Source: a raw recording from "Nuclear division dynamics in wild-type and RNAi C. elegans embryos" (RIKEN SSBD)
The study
A collection of 3D time-lapse recordings of early C. elegans embryos, either wild type or with one gene silenced by RNAi, made to measure nuclear division dynamics.

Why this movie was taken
It is one of the wild-type (N2) recordings in the collection, with no gene silenced; it was not selected for what it shows and may be uneventful. Imaging is label-free differential interference contrast (DIC): there is no fluorescent marker, and grey levels show optical relief, not the amount of any molecule. The six panels are six focal planes of the same embryo, 3.5 µm apart, in reading order, so a nucleus can pass from one panel to the next; they are not six embryos. Scale 0.158 µm per pixel. There are 180 frames, 40 s apart, from 0 to 119.3 min; time zero is the start of recording, and time since fertilisation is not recorded. Anterior is not marked. Each frame was shrunk and divided by its median brightness, so overall brightness changes between frames cannot be interpreted. 25 frames are missing from this copy and are black; anything happening then is not seen. Anything lying between planes may be blurred or missed.

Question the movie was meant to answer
When and where do nuclei divide in an untreated early embryo, and how do their number, size and position change over time?

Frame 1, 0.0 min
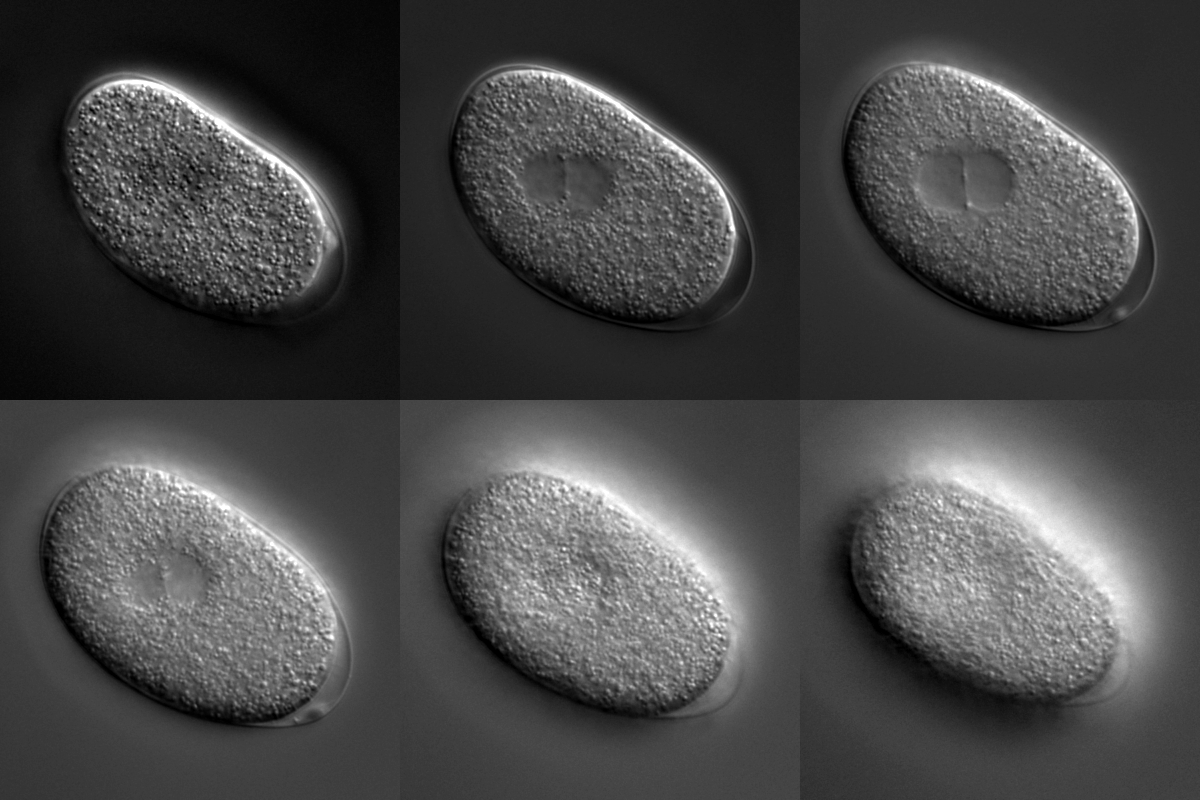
This is a one-cell *C. elegans* embryo shortly before its first mitosis. Two clear pronuclei, one from the oocyte and one from the sperm, already lie pressed together in the middle planes, and the straight line between them is where their envelopes abut. Yolk granules and other organelles crowd the cytoplasm and give it its rough relief, whereas the pronuclei exclude them and look smooth. An eggshell encloses the single cell, and no cleavage furrow is present.

From other work, sperm-derived centrosomes organise the microtubules that bring the pronuclei together, usually in the posterior half. Dynein-dependent forces then centre and rotate the complex so that the spindle forms along the long axis. PAR polarity later pulls the spindle posteriorly, giving a larger AB and a smaller P1 that divide at different times. The recording will follow this unperturbed timetable of division and nuclear positioning.

Here the pair sits somewhat off-centre, and its interface, where centrosomes normally flank the pronuclei, is still oblique to the long axis, so centration and rotation are probably incomplete. A small body in the gap at the opposite end may be a polar body. That would make that end anterior and place the pronuclei slightly posterior, but this needs confirmation from the first division.

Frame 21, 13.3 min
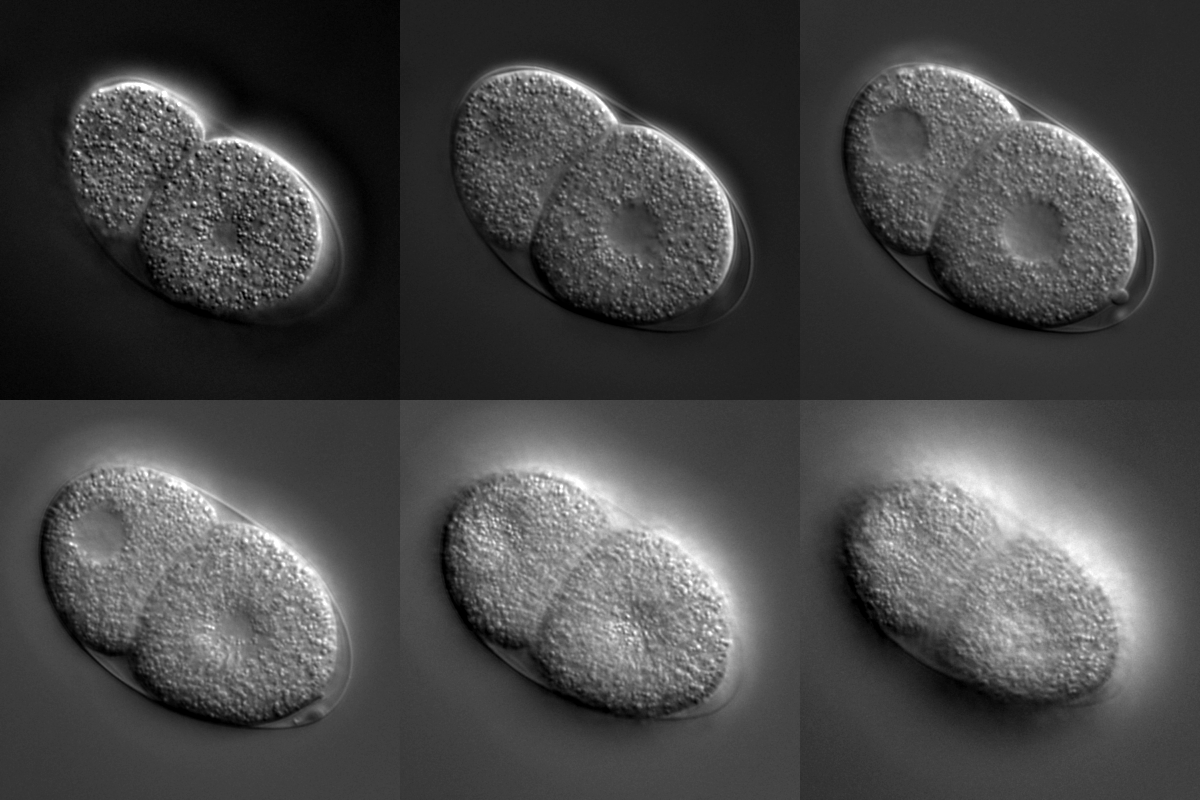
The zygote has completed its first, asymmetric mitosis, and AB is now probably entering the second ahead of P1. By 2 min the pronuclei had moved toward the centre and their interface lay closer to the long axis, as expected if dynein-driven centration and rotation were finishing; their shrinking, less distinct outline suggests envelope breakdown was starting. By 6.7 min a furrow had split the cell unequally. The larger daughter lies at the polar-body end, supporting that end as anterior and identifying the cells as AB and P1.

By 11.3 min each had a round nucleus, P1's nearer its posterior end. AB's nucleus then shifted about two planes (~7 µm) within 2 min, toward the cell's middle. Its edge is now ragged, granules radiate around it, and AB is rounder and bulges into P1, while P1's nucleus remains smooth. Clearings above and below AB's nucleus may be asters, implying a spindle tilted through the focal planes.

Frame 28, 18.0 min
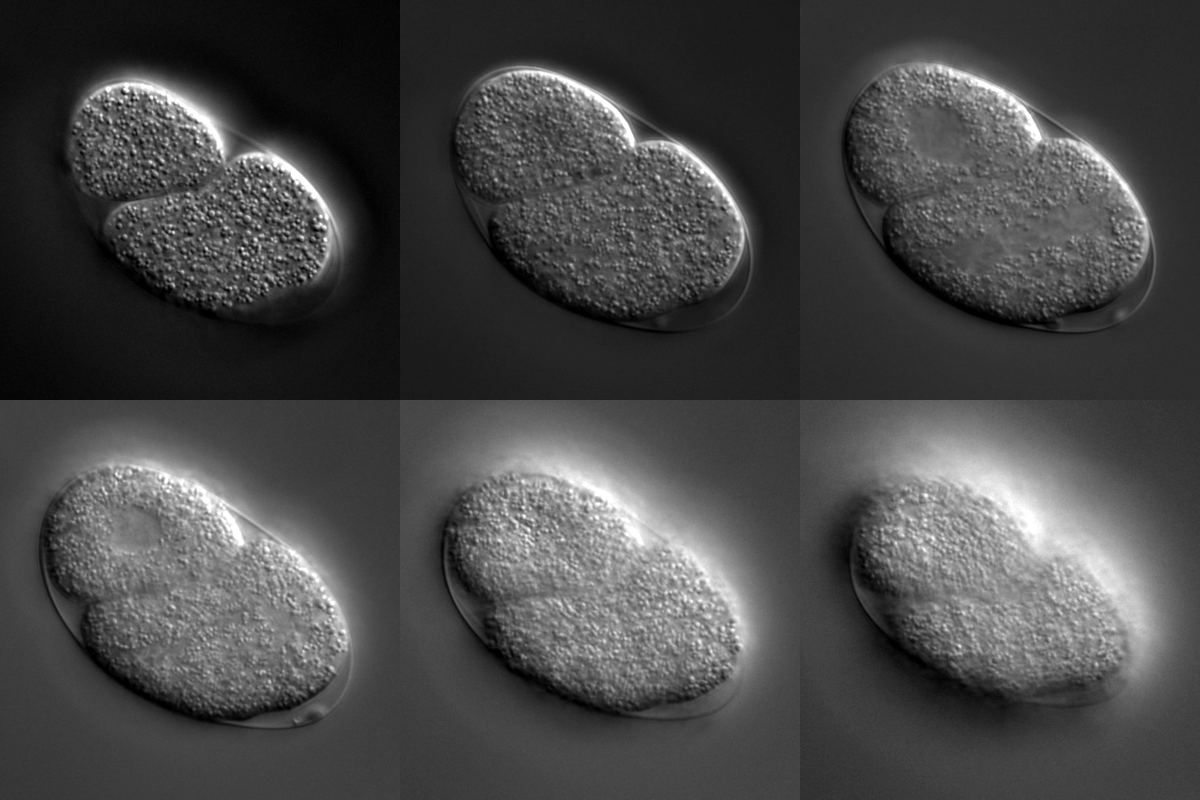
AB has gone through nuclear envelope breakdown into probable anaphase while P1 lags, the expected AB-first timing. AB's large clear nucleus persisted to 14.7 min, then gave way by 16 min to a smaller, granule-invaded clearing. By 16.7-17.3 min, radial clearings near opposite focal extremes of AB supported two asters, with the spindle nearly along the viewing axis.

Within the next 40 s, AB lengthened obliquely and a clear spindle-like band appeared across a middle plane. Either the spindle skewed within the embryo or the embryo rolled in its shell; both may have contributed, since the polar body and cell contact shifted too. In other embryos, shell confinement skews the lengthening AB spindle, placing ABp beside P1 and establishing the dorsal-ventral axis. AB's extension alongside P1 fits that, but no furrow is visible yet.

P1's nucleus remains a smooth clearing, now more central with a softer edge, perhaps approaching mitosis.

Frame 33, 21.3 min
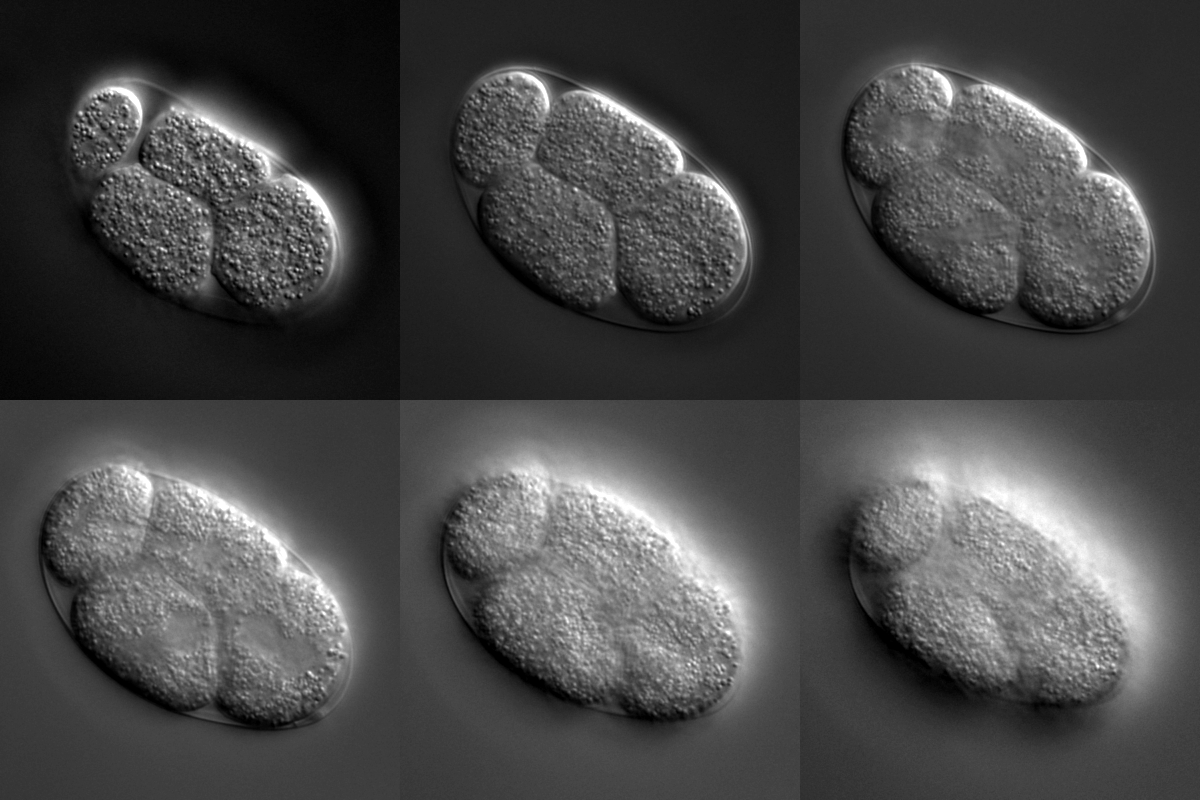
AB and then P1 have completed cytokinesis, taking the embryo to the four-cell stage. At 18.7 min AB's cortex furrowed across its elongated spindle axis, and by 19.3 min a boundary separated anterior ABa from ABp, which lies beside P1. P1's round nuclear clearing meanwhile became an elongated, spindle-like zone with paired clearings, so P1 had entered mitosis. By 21.3 min it had split unequally into small posterior P2 and larger EMS; furrowing began in the gap after 20.0 min. P1 thus lagged AB by roughly two minutes, consistent with PAR-dependent timing differences known from other work.

The diamond arrangement supports the skewed-spindle reading: ABp marks dorsal and EMS ventral, with left-right roughly along the viewing axis. P2 now touches both ABp and EMS, contacts that elsewhere carry Notch and Wnt signals, respectively. Smooth clearings in ABa and ABp are probably reforming nuclei; those flanking the P2-EMS boundary may be earlier telophase regions.

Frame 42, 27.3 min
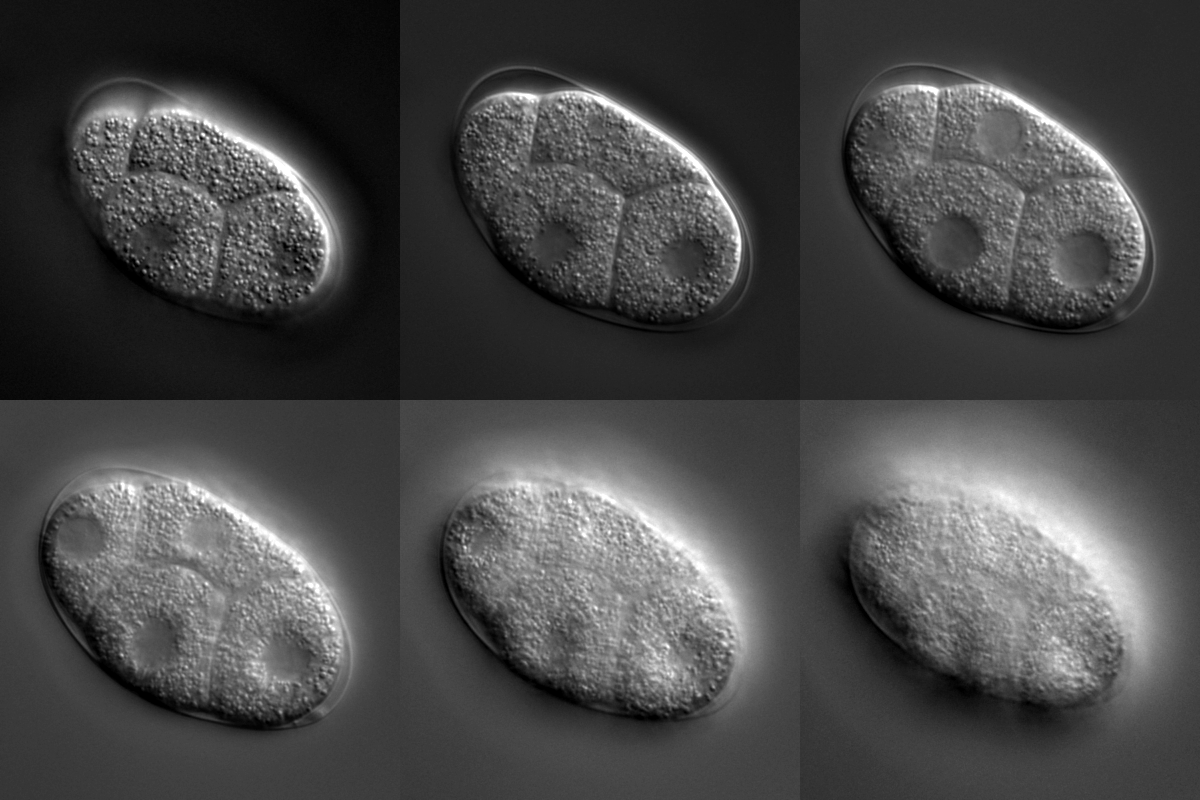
The four-cell embryo is now in interphase: nuclei are re-formed and growing, and no new furrow has started. In ABa and ABp, small round clearings at 22.7 min become large, sharply bounded nuclei spanning several planes by 27.3 min. EMS and P2 nuclei enlarge too but stay smaller, as expected from their later birth. This confirms the earlier telophase reading. Nuclear import and S phase probably accompany the growth, since early embryonic cycles lack obvious gap phases, but DIC cannot show replication.

P2's nucleus moves away from the EMS boundary and about one plane deeper, while EMS's settles farther inside its cell. Microtubule-based positioning is likely, though tilting of the cells could contribute.

The cells also relax from rounded mitotic shapes and press together. The EMS-ABa notch flattens, returns by 25.3 min, then closes again, suggesting fluctuating cortical tension and adhesion. By 27.3 min P2 is flattened against its neighbours, and a gap has opened between P2/EMS and the shell. P2 keeps both of its signalling contacts.

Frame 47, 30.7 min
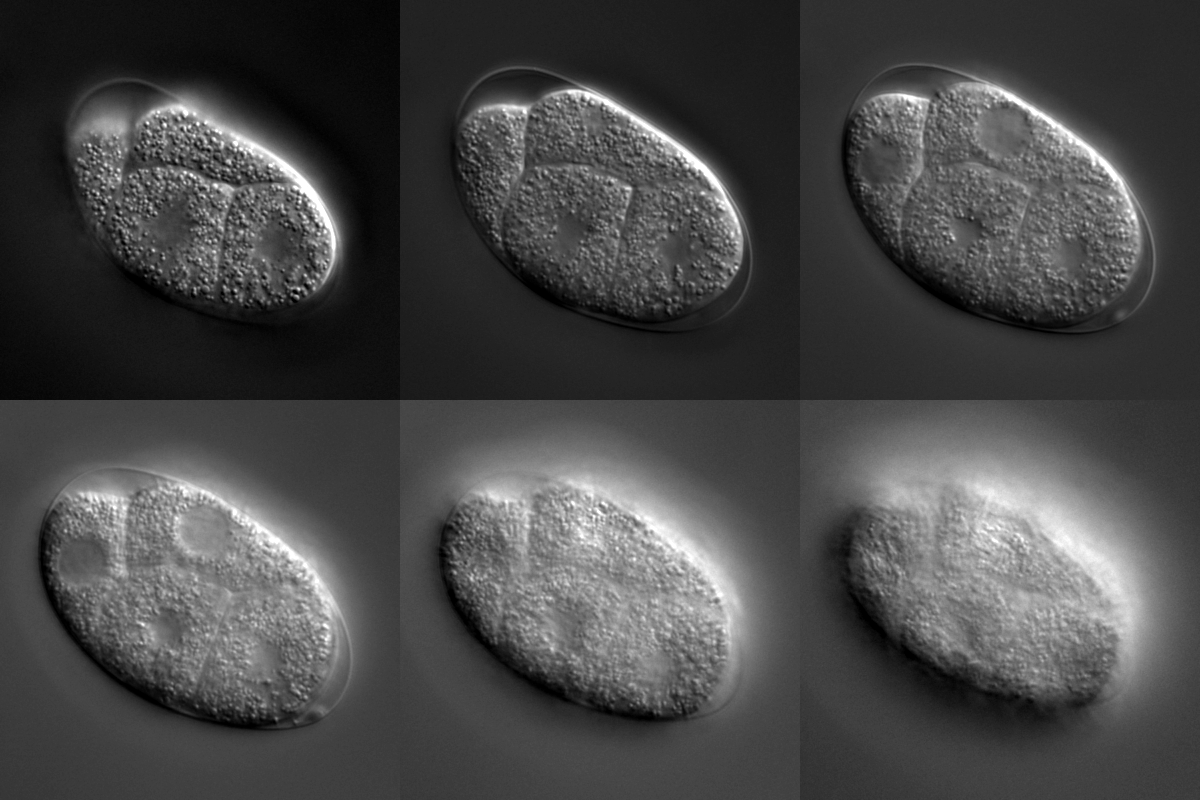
ABa and ABp have entered mitosis nearly together, while EMS and P2 remain in interphase, as expected from inheriting the faster AB cycle. Their large nuclei shrink and lose their sharp edges between 28.0 and 30.0 min, ABp's apparently slightly first, and by 30.7 min granules have invaded both areas, so both nuclear envelopes have probably broken down. EMS and P2 keep smooth, bounded nuclei.

Broad clearings now lie over both AB daughters in the uppermost plane, with a fainter one deep in ABp. These are probably asters of spindles near the viewing axis, which would give the left-right divisions known from other embryos. Chromosomes cannot be seen, and neither cell has furrowed.

ABp's border with P2 bows toward P2, consistent with mitotic rounding. P2 withdraws from the uppermost plane, and the P2-EMS border appears in the deepest, suggesting a tilt or slight roll. ABa also pulls from the anterior shell, exposing a small body, probably the polar body.

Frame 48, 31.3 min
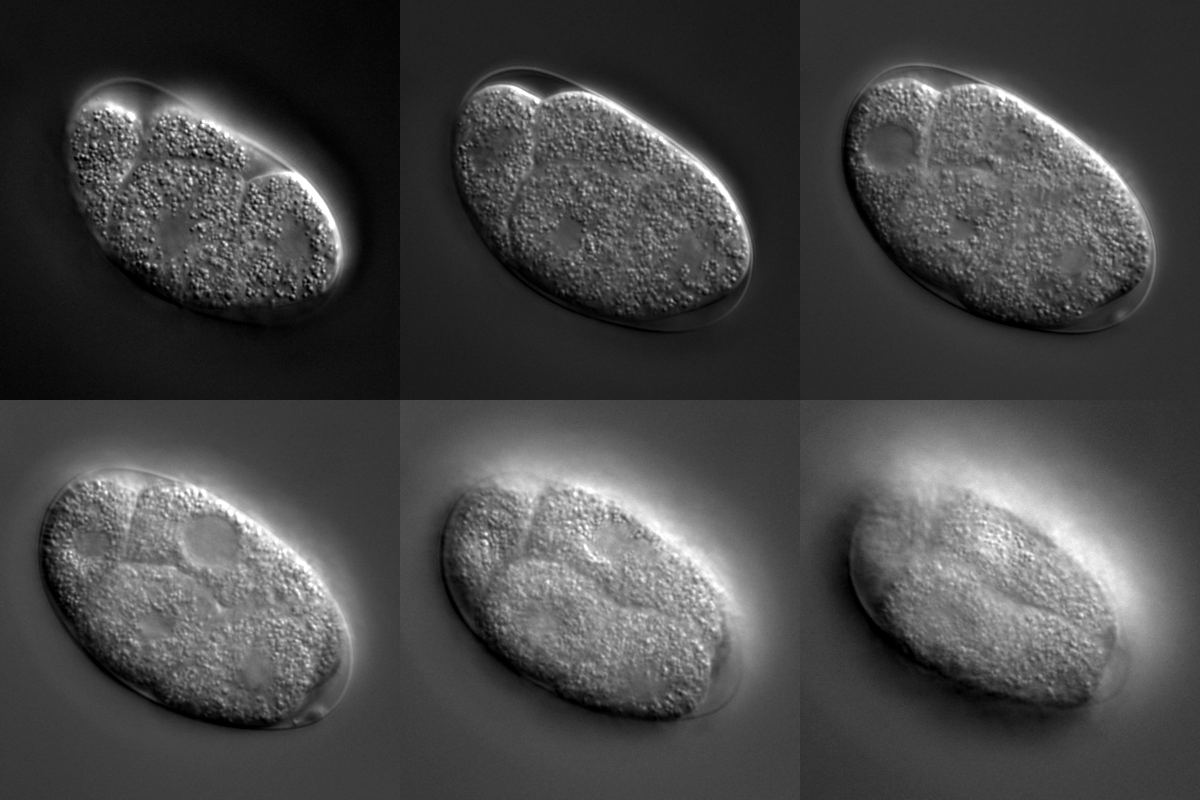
ABa and ABp are probably elongating their spindles in anaphase, and all four cells shift within this 40 s. Their clearings persist in the uppermost plane, while broad clearings are now plainer deep in ABp and fainter in ABa, with granular cytoplasm between them. This strengthens the reading of spindles near the viewing axis. The upper clearings lie slightly farther anterior and the deep ones farther posterior, suggesting both spindles are beginning to skew. In other embryos, this cortex-driven skew places the left daughters anterior and gives the embryo its handedness; cell shifts alone could also offset the clearings here. Neither cell has clearly furrowed.

EMS draws back from ABa in the uppermost plane, opening a gap beneath the shell, and its nucleus moves about one plane deeper. P2 moves back up into that plane, its nucleus slightly shallower. These opposite shifts point to local rearrangement, perhaps with some rolling, rather than focus drift. Both nuclei remain smooth and bounded, so EMS and P2 are still in interphase.

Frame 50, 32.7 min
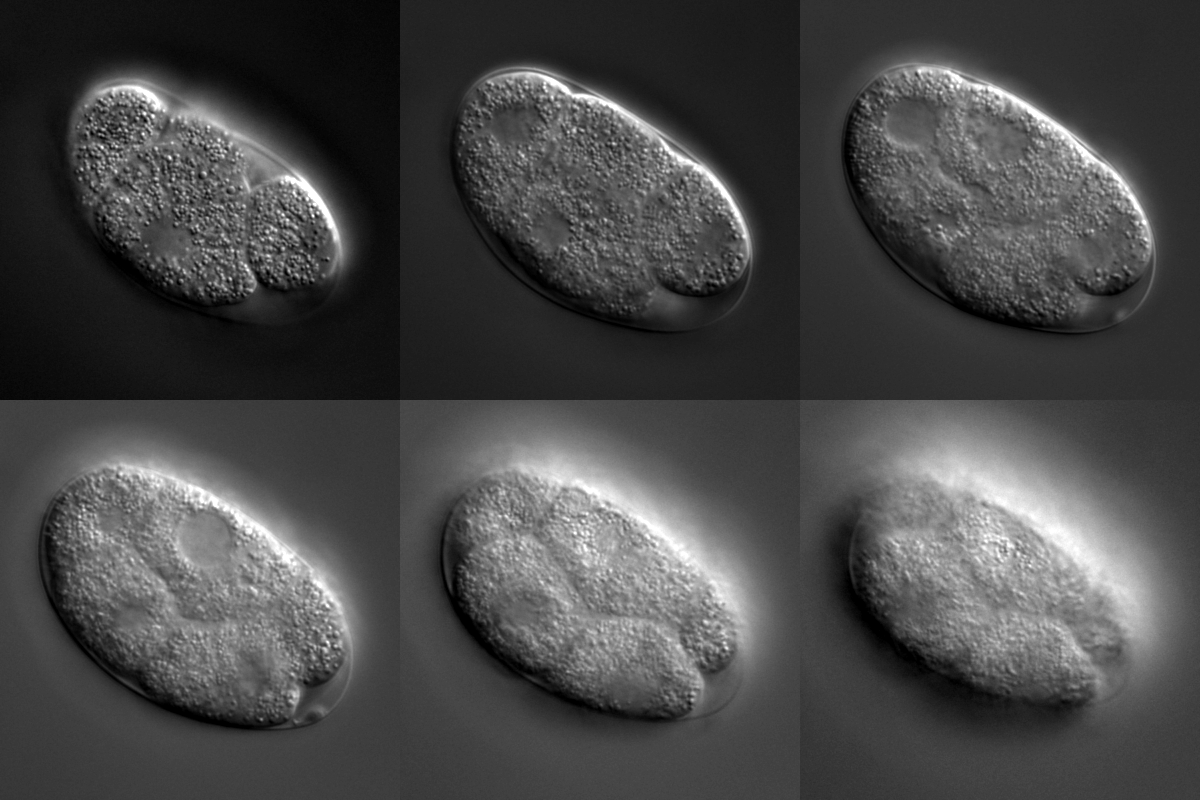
ABa is in cytokinesis, and ABp is probably in late anaphase or telophase beside it. From 32.0 min ABa's smooth anterior outline develops a notch that deepens by 32.7 min and runs obliquely through the middle planes, separating a rounded upper mass from a deeper one. Each mass holds a clearing, as expected if the furrow cuts between separating spindle poles. ABp has paired upper and deep clearings, but its furrow is not clear.

In ABp, the upper clearing now lies well anterior of the deep one, strengthening the case for skewing; ABa's offset is smaller. In other embryos, actomyosin-driven chiral flows help turn these spindles and move left daughters anteriorly. Here the upper daughters are therefore probably the left ones.

EMS loses its visible border with ABp in the uppermost plane, so ABp's upper part has probably slid over it. EMS's nucleus shifts shallower, while P2 presses into the former posterior gap. Both nuclei remain bounded and in interphase.

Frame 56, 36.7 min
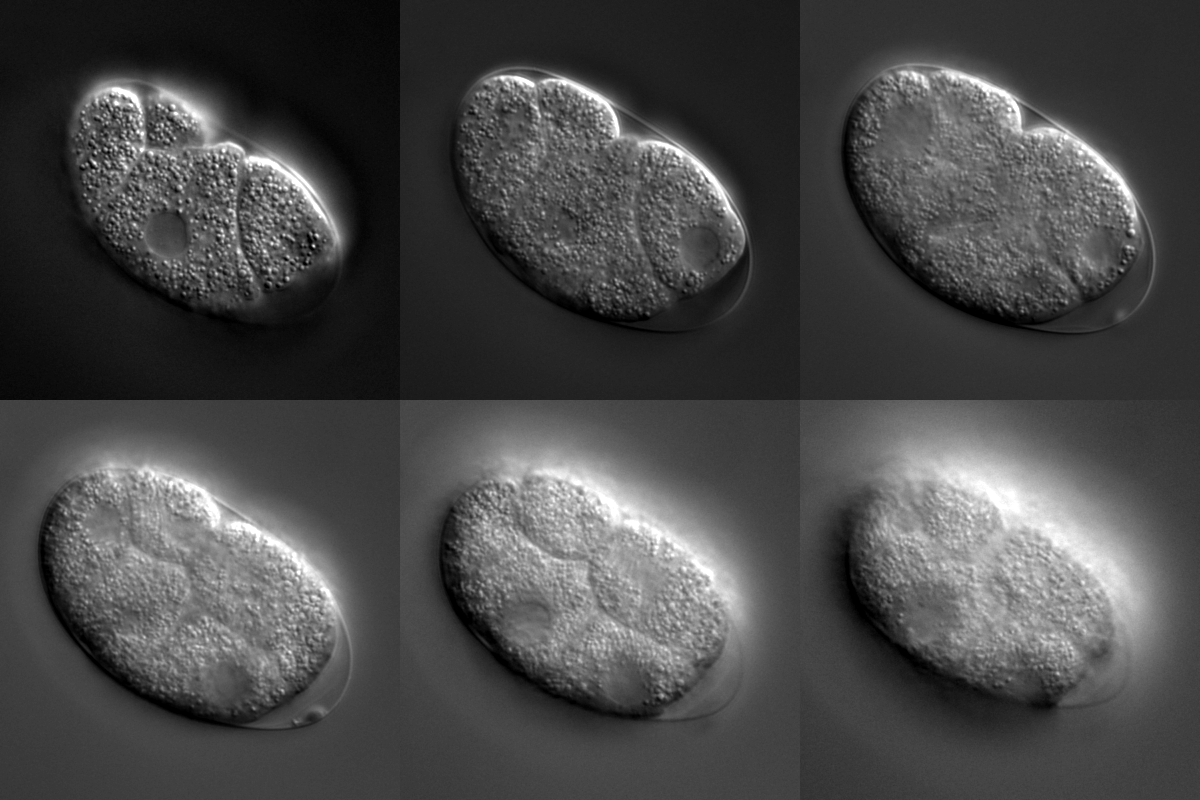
EMS is now dividing along the anterior-posterior axis, and the four AB granddaughters have re-entered interphase. EMS's nucleus keeps its outline to 33.3 min, then fades over the next 1-2 min, suggesting envelope breakdown. A ventral notch appears at 36.0 min and deepens by 36.7 min, with a border reaching the deep planes. The posterior part touching P2 should be E, and the anterior part MS, giving about seven cells. In other embryos, Wnt and Src signals from P2 align this spindle and specify E's gut fate; P2's contact here fits that, but DIC cannot show the signalling.

ABpl, ABpr, ABal and ABar have reforming nuclei, sharpest in ABpl from 34.7 min. ABp's two nuclei support completed mitosis, although its furrow was poorly seen. ABal spreads against ABpl and its nucleus rises about one plane, while the anterior notch closes and the cells withdraw from the shell.

P2's clearing, still round at 36.0 min, is now diffuse, so it is probably entering mitosis after EMS.

